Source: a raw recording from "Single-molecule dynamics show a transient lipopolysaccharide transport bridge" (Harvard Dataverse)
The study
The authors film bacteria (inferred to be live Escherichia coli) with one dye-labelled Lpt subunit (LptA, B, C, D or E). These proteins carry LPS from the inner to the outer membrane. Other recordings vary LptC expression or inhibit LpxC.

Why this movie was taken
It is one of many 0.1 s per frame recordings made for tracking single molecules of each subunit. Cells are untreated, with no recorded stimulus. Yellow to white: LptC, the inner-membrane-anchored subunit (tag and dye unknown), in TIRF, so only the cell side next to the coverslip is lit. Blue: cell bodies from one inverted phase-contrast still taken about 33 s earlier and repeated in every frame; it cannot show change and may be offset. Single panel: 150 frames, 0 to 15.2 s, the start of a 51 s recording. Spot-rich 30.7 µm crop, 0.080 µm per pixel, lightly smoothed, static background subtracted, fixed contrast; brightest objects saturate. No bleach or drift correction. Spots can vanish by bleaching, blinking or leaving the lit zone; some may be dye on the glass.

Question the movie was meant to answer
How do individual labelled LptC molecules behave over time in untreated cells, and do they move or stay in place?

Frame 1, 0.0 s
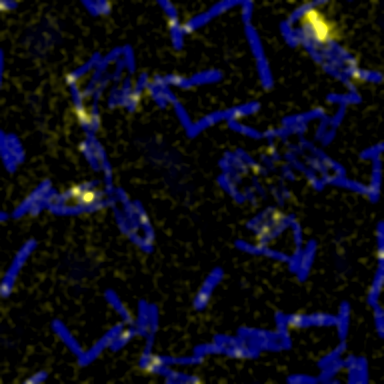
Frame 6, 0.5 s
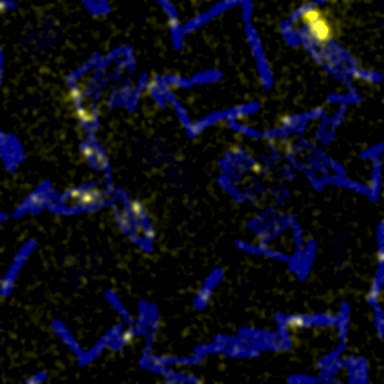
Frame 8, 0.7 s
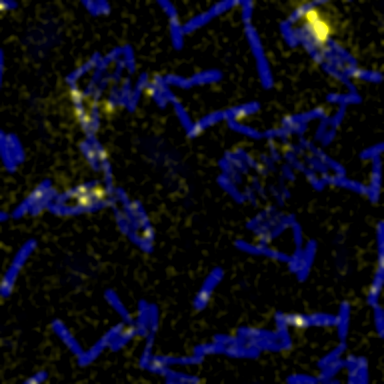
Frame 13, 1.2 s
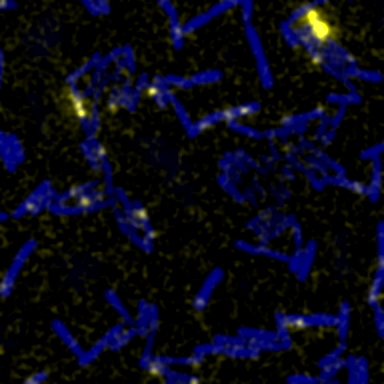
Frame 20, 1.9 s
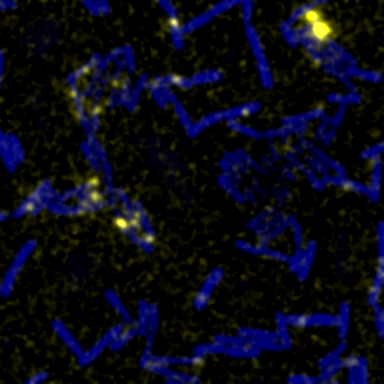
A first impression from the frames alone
LptC reuses a small set of membrane sites after empty gaps of seconds. Seen: bright LptC spots recur near a few places. The upper cluster's outer corner is lit at about 0.5-2.2, 4.7-7.8, 8.7-10.8 and 13.6-15.2 s. The adjoining group's central site is lit in most sampled frames from 6.9 to 11.6 s and again within about 0.5 µm at 13.9-14.3 s. The oval group's site is lit from about 2.4 to 7.6 s, then nearby at 9.9, 11.2-12.5 and 14.3 s. Inference: gaps of seconds are harder to explain by short blinks, so a longer-lived partner such as an LptDE-anchored bridge stub could capture successive LptC molecules. A favoured membrane-glass contact or a long dark state would look the same. Return positions differ by a few tenths of a µm, so exact reuse is not shown.

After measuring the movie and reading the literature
LptC spots recur; reuse of emptied sites unproven
Bright LptC spots do reappear near three places, but most are molecules sliding along narrow lit strips of cell, and across three movies returns to sites that had really been empty for a second are about as frequent as chance predicts (37 against 33.5).

First, what could not be tested. The claim needs fixed-cell dark times, an unrelated membrane protein, and LptC with LptD in two colours; none was available. The LptD movie had only 11 dwells. The test that could be run, returns to sites really empty for a second, came out against the claim: 5 against 5.1 expected in this movie, and 37 against 33.5 summed over three LptC movies.

LptC is anchored in the inner membrane: bound, it should sit still; free, it should slide. The first reader saw spots return to three places and suggested a lasting partner catching one LptC after another.

The recurrences are in the pixels. Spots are 26-fold denser in cells than background and drift is at most 40 nm. But of 18 tracks touching the three places, 16 move more than 0.4 um, and kymographs show sliding. The oval place has one long dwell and no second. The adjoining place has four dwells, none returning within 160 nm. The corner is different: 3 of 6 dwells return against 1.0 expected (p=0.040, uncorrected, place chosen by eye), one within 48 nm.

I drew random positions from where mobile LptC was seen nearby. Returns of any kind within 160 nm were 14 against 9.3 here (p=0.046), 37 against 23.8 in LT16-1885-006 (p=0.007) and 22 against 17.8 in LT16-1830 (p=0.14). Pooled, 73 against 50.7 (p=0.005), still 51 against 39.4 (p=0.040) without often-lit spots. So short-range recurrence does modestly exceed this null. The excess lies mainly where the site never emptied for a second, which fits a slow or flickering molecule better than replacement; this is inference. That filter may also discard real hotspots. The result depends on settings: main at threshold 40 gives 13 against 14.1, but at 0.32 um 29 against 20.3 (p=0.015).

Processing could contribute. Smoothing and thresholding split one dim or wobbling molecule into several 'dwells'; the still-frame sampling shown to the reader hid the sliding; the spot-rich crop favours busy places; and only 15 of 51 s was available. Static background subtraction is constant in time and would not create returns.

Seeded reuse of 20% would be found in 98-100 of 100 trials, 10% in only 60-74, so a small recaptured fraction remains possible for LptC in these movies; nothing here shows that LptDE or a bridge stub is involved.

The source paper could not be opened. The nearest paper opened, PMC9320997, maps confinement hotspots generally. Searches found no repeat LptC capture, but since reuse is not established, that is not evidence of novelty.

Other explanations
1) Flicker, dark state or fragmentation of one slow molecule (about 15% as main cause; probably much of the pooled excess). For: the excess sits in returns whose site was not empty for 1 s (36 of 73, against about 17 expected by subtraction); 6/18, 6/37 and 10/33 LptC returns are joined by an unbroken chain of nearby spots. Against: chains in crowded cells can join different molecules. Fixed-cell dark times: not available.
2) Often-lit or stuck spots (about 5% for the named places). For: y360 x198 lit 132 frames, y108 x320 lit 122; 9 of 18 main-movie returns come from three often-lit objects outside the named groups. In LT16-1830 removing spots lit over 60 frames takes 31 vs 20.9 to 8 vs 11.4. Against: the filter can also remove a genuinely reused site.
3) Membrane-glass contact patch or raised lighting (about 5% beyond strip geometry). Not separable without an unrelated membrane protein.
4) Lasting Lpt partner recapturing LptC (about 5-8%). For: corner 3 of 6, the 48 nm return, LT16-1885-006. Against: no empty-site excess in the main movie or LT16-1830; no two-colour LptD data.

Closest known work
Nearest opened: PMC9320997 (passages), which maps confinement hotspots of membrane molecules from single-molecule tracks; same idea of recurrent confinement zones, but a method paper, not Lpt. Left as new if real: successive LptC capture at one Lpt site, which is not established here. PMC10842706 (source; tried, could not be opened): transient bridge by title. PMC13742822 (opened, abstract only): LptB2FGC-LptH structures, no cell tracking. PMC10794137 (opened, passages): antibiotic trapping LPS in the transporter, no site reuse. PMC8727689 (not opened, abstract only): LPS-dependent Lpt complex stability, bulk.

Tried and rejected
- First null (dwell-density in a lit mask): about 2-fold excess at 160 nm in all five testable movies, LptB and LptA included. Rejected as too permissive, since the mask is wider than the strips and fixed spots counted.
- Results against my reading, mobile null. With no spots removed: main 18 vs 10.2, p=0.007 (25 px radius only; 14 vs 9.5, p=0.090 at 15 px), LT16-1830 31 vs 20.4, p=0.007, LptB 28 vs 18.5, p=0.010; LptA 21 vs 19.4, p=0.35. Main at 4 px: 29 vs 20.3, p=0.015, and 24 vs 17.4, p=0.010 with often-lit spots removed; threshold 25 at 2 px 16 vs 10.6, p=0.040. Pooled p=0.005-0.04 in most settings at 2 px.
- Results the other way: main at threshold 40, 13 vs 14.1; main at 1.5 px, 7 vs 7.1; pooled at 1.5 px with often-lit spots removed, 27 vs 29.2.
- No multiple-test correction. The mobile null may itself contain reuse (conservative); dwell fragments of one molecule inflate the observed count (anti-conservative).
- LptB and LptA are weak controls: 20% seeded reuse found in 49/100 and 33/100.

